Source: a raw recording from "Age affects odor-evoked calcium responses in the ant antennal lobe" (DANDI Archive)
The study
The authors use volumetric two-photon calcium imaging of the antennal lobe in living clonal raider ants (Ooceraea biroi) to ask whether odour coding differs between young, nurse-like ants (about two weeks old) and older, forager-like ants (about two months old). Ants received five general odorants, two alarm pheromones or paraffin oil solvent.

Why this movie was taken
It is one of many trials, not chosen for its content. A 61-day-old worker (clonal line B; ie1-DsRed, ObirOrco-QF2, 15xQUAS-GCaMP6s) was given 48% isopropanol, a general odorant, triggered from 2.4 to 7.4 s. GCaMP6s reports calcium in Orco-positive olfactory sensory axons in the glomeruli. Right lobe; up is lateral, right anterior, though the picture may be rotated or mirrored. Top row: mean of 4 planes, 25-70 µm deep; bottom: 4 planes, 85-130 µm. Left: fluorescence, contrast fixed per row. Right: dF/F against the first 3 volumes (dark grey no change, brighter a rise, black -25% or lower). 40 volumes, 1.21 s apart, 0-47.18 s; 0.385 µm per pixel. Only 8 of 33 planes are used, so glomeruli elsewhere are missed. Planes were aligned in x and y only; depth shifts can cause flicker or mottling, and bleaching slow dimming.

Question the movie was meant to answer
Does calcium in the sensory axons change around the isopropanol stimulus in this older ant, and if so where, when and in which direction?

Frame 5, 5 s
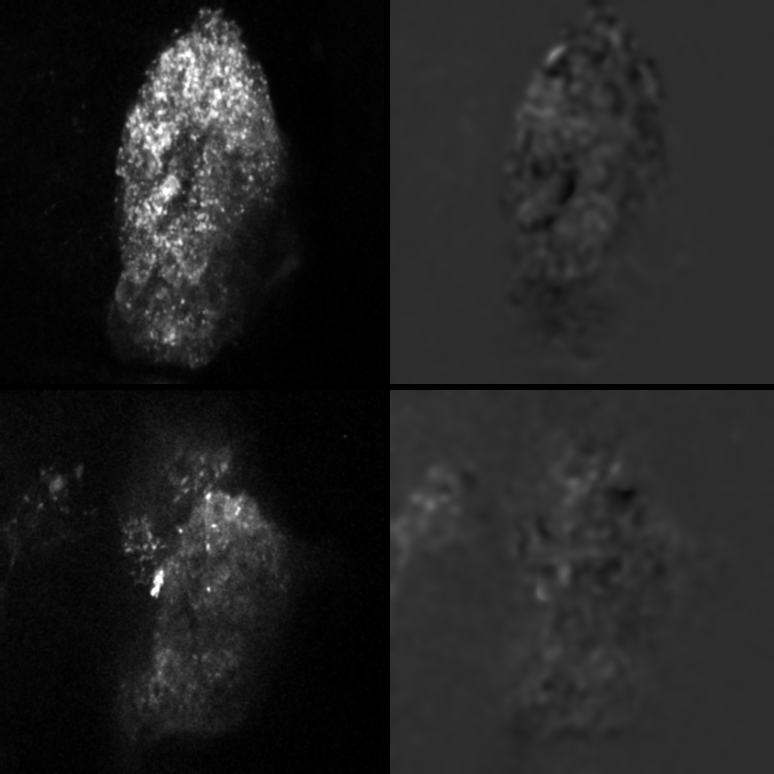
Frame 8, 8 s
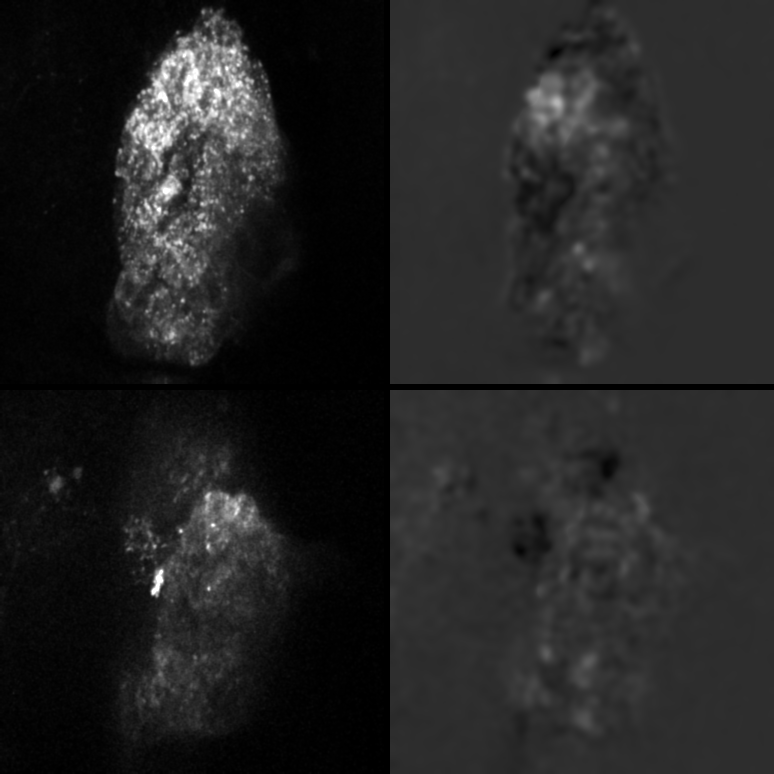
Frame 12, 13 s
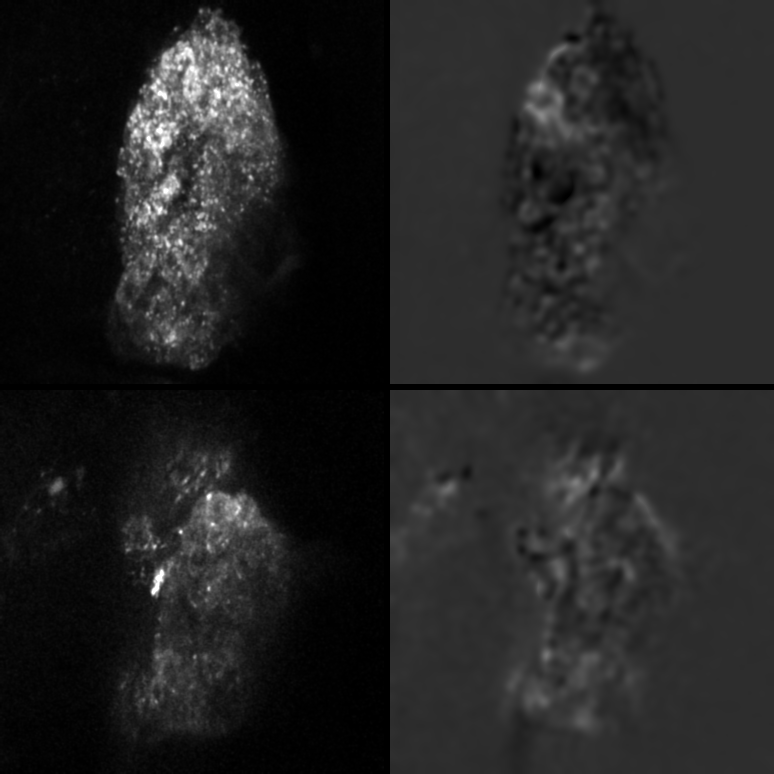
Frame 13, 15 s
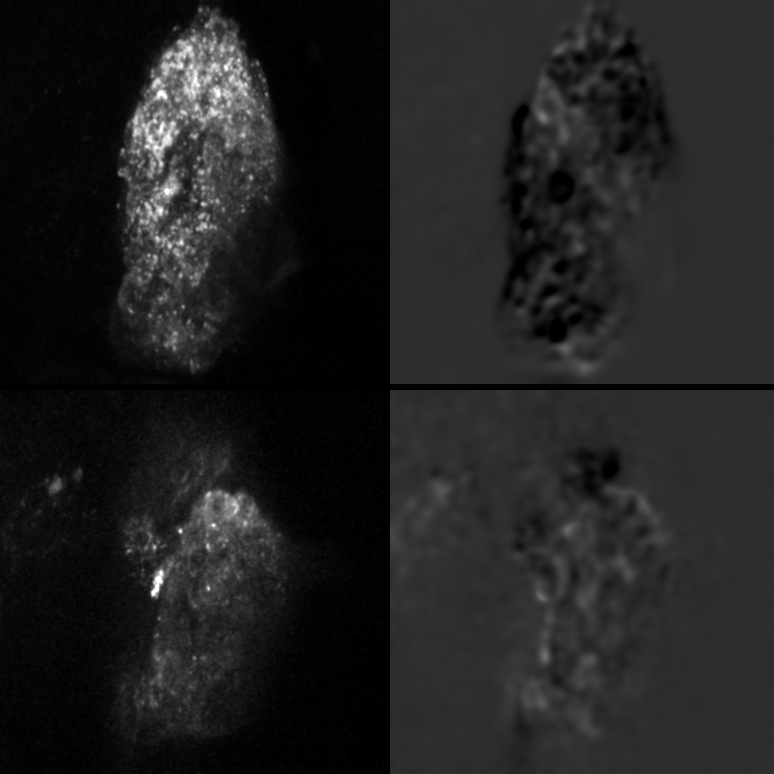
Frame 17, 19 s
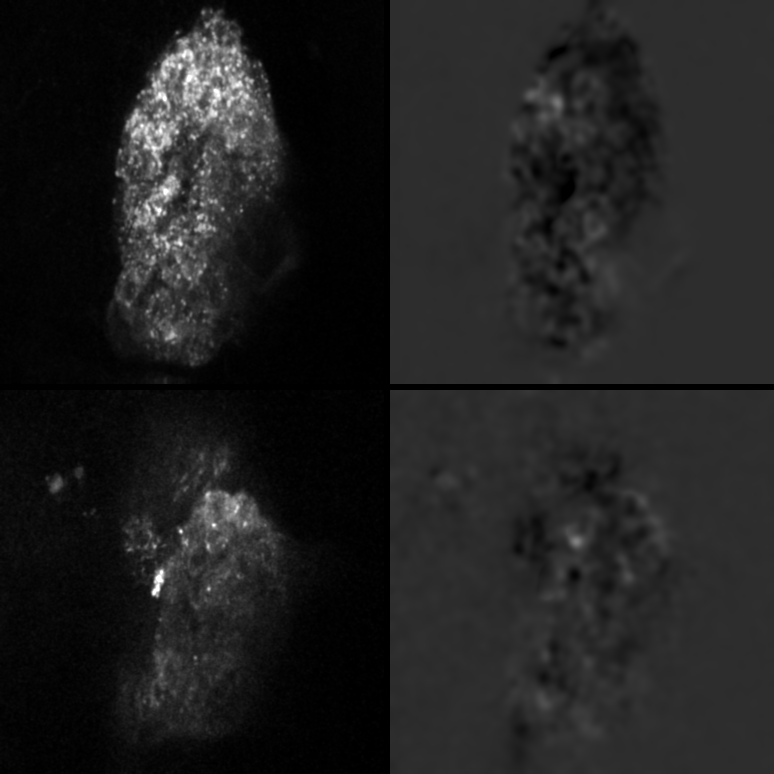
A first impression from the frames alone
One local, slow odour response that peaks after the pulse and takes about 15 s to decay. Seen: the patch rises from 5 s, grows in each volume to about 40% at 8 s (pulse ends at 7.4 s), is still about 20% at 13 s and about 11% at 19 s, and reaches baseline by about 24 s. It does not follow the mosaic, which was strongest at 4 s and 28-31 s. Notes: the same terminals rose in another isopropanol trial but not with ethylpyrazine. Established: GCaMP6s decays over about a second or more, so the sensor alone does not readily explain 15 s. Inference: retained isopropanol, prolonged receptor firing or slow calcium clearance in the terminals. Such persistence would blur the timing information passed to projection neurons.

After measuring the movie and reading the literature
A slow, local smell response in an ant
In one recording of an old ant given a five-second puff of isopropanol, one small patch of smell-nerve endings brightened by about 40% around the end of the puff and then faded over many seconds, but no solvent trial or odour measurement was available to say why the fade was slow.

Three tests this claim needs could not be run: a paraffin oil trial, an odour trace and three-dimensional registration. The cause of the slow fade is therefore untested.

What is seen, in one trial of one 61-day-old ant, is a local response to isopropanol. From about 5 s a lateral-posterior patch of sensory axon endings brightened, reaching a little over 40% by 8.5-9.7 s, with neighbours at 15-20%. Relative to the upper lobe it averaged +42% over f7-12; none of 400 control discs exceeded 14%. It moved by at most 0.6 px and followed neither the mottling nor a depth-sensitive deep patch. Against this, its fine texture weakened during the response, and removing components fitted to all frames halved the peak. Each panel averages four planes 15 µm apart, so small depth changes could shape the trace, but are unlikely to make a rise of this size, place and timing.

The clock readings are softer. The peak comes one or two volumes after the nominal end, so 'after the pulse' is not resolved. Tau is 7-9 s raw and 20-32 s after allowing for dimming, with a drift range of 15-42 s or wider. Raw signal is still +8% at 24-27 s. What stands is that 36% (raw) to 63% (corrected) of the peak remains at f16-18, where an assumed 2 s sensor half-time would leave about 3%.

Two of three other isopropanol movies show a similar rise. In the same ant it is +21% early, but the later window and the slow decay do not beat the null, and the best site is offset by about 8 µm. In another ant a similarly placed patch rises 40% and fades with tau 7 s (range 4-20 s); the match is by eye. Ethylpyrazine in the same ant gives 0% at the site; propionic acid in another ant gives none.

Strong isopropanol sites in the same ant decay with tau about 14 s and an ethylpyrazine site peaks at f27, which favours prolonged input over something special to this patch. Neighbours tend to fade sooner, but drift gives 5-27% odds against. Lost timing in projection neurons was not tested.

Two nominally identical trials differed greatly: two deep sites rose 168% and 105% in one and 7% here. Effective dose or state varies, so one trial cannot fix a decay time.

The source paper (PMC11265976) already uses late windows and notes slower decline for 3-hexanone in one glomerulus of old ants. Prolonged axon calcium is known in flies (PMC5960692). Only the odorant and place are left as new.

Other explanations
Slow calcium clearance or persistent presynaptic calcium in these terminals (about 20%): fits the core outlasting its neighbours, but that difference is not secure, and the one same-site trial gives no clean decay. Depth drift or baseline choice stretching the tail (about 50% as a contributor, about 5% as the whole): control discs drift up to 16% by f26-31, and the corrected core loses about 10 points at f31-33 when the deep patch also collapses. Sensor kinetics alone (under 10%): an assumed 2 s half-time leaves about 3% ten seconds after offset against 36-63% seen. Air flow or solvent: paraffin trials missing; only the same-ant ethylpyrazine trial speaks against it (about 7%).

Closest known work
Nearest: PMC11265976 (opened): same data, odorant and age; reports slower decline for 3-hexanone in PGb of old ants. Left as new: only a different odorant and place, in one trial. PMC5960692 (opened, passages): fly Orco sensory axons show on, off and prolonged classes after 10 s pulses, with PID-checked near-rectangular odour; same kind of stimulus-outlasting axon calcium, but most positive responses fell rapidly and reached baseline within the 20 s recording. PMC6581506 (opened, passages): calcium in fly receptor axon terminals is sustained and does not follow antennal firing; about adaptation during stimulation. PMC3499765 (opened, passages): receptor type sets fly sensory spike dynamics. PMC13733831 (only abstract available): slow spontaneous calcium events in O. biroi pupae, no odour. The earlier O. biroi imaging study (ref. 18) was not retrievable under the id tried.

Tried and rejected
Depth shift as the source of the rise: judged unlikely by local registration, mosaic and deep-patch correlations and held-out regression, but each panel averages 4 planes 15 µm apart, so this is not a 3-D test. The all-frames PC regression halved the peak; PCs also absorb slow decay, so I weigh it less but count it against. The first null for the same-ant trial included its real medial response and was redone without that zone. Free-offset fit of the corrected core gave an unusable tau of 88 s. My earlier statement that neighbours definitely fade faster was withdrawn after the drift test. Third isopropanol ant: motion dips after f25 make late decay unusable. Field shift as the reason the deep lobe lit up in the other same-ant trial: deep planes match at r = 0.93, yet two deep sites rise 168% and 105% against 7% each here; cause unknown.

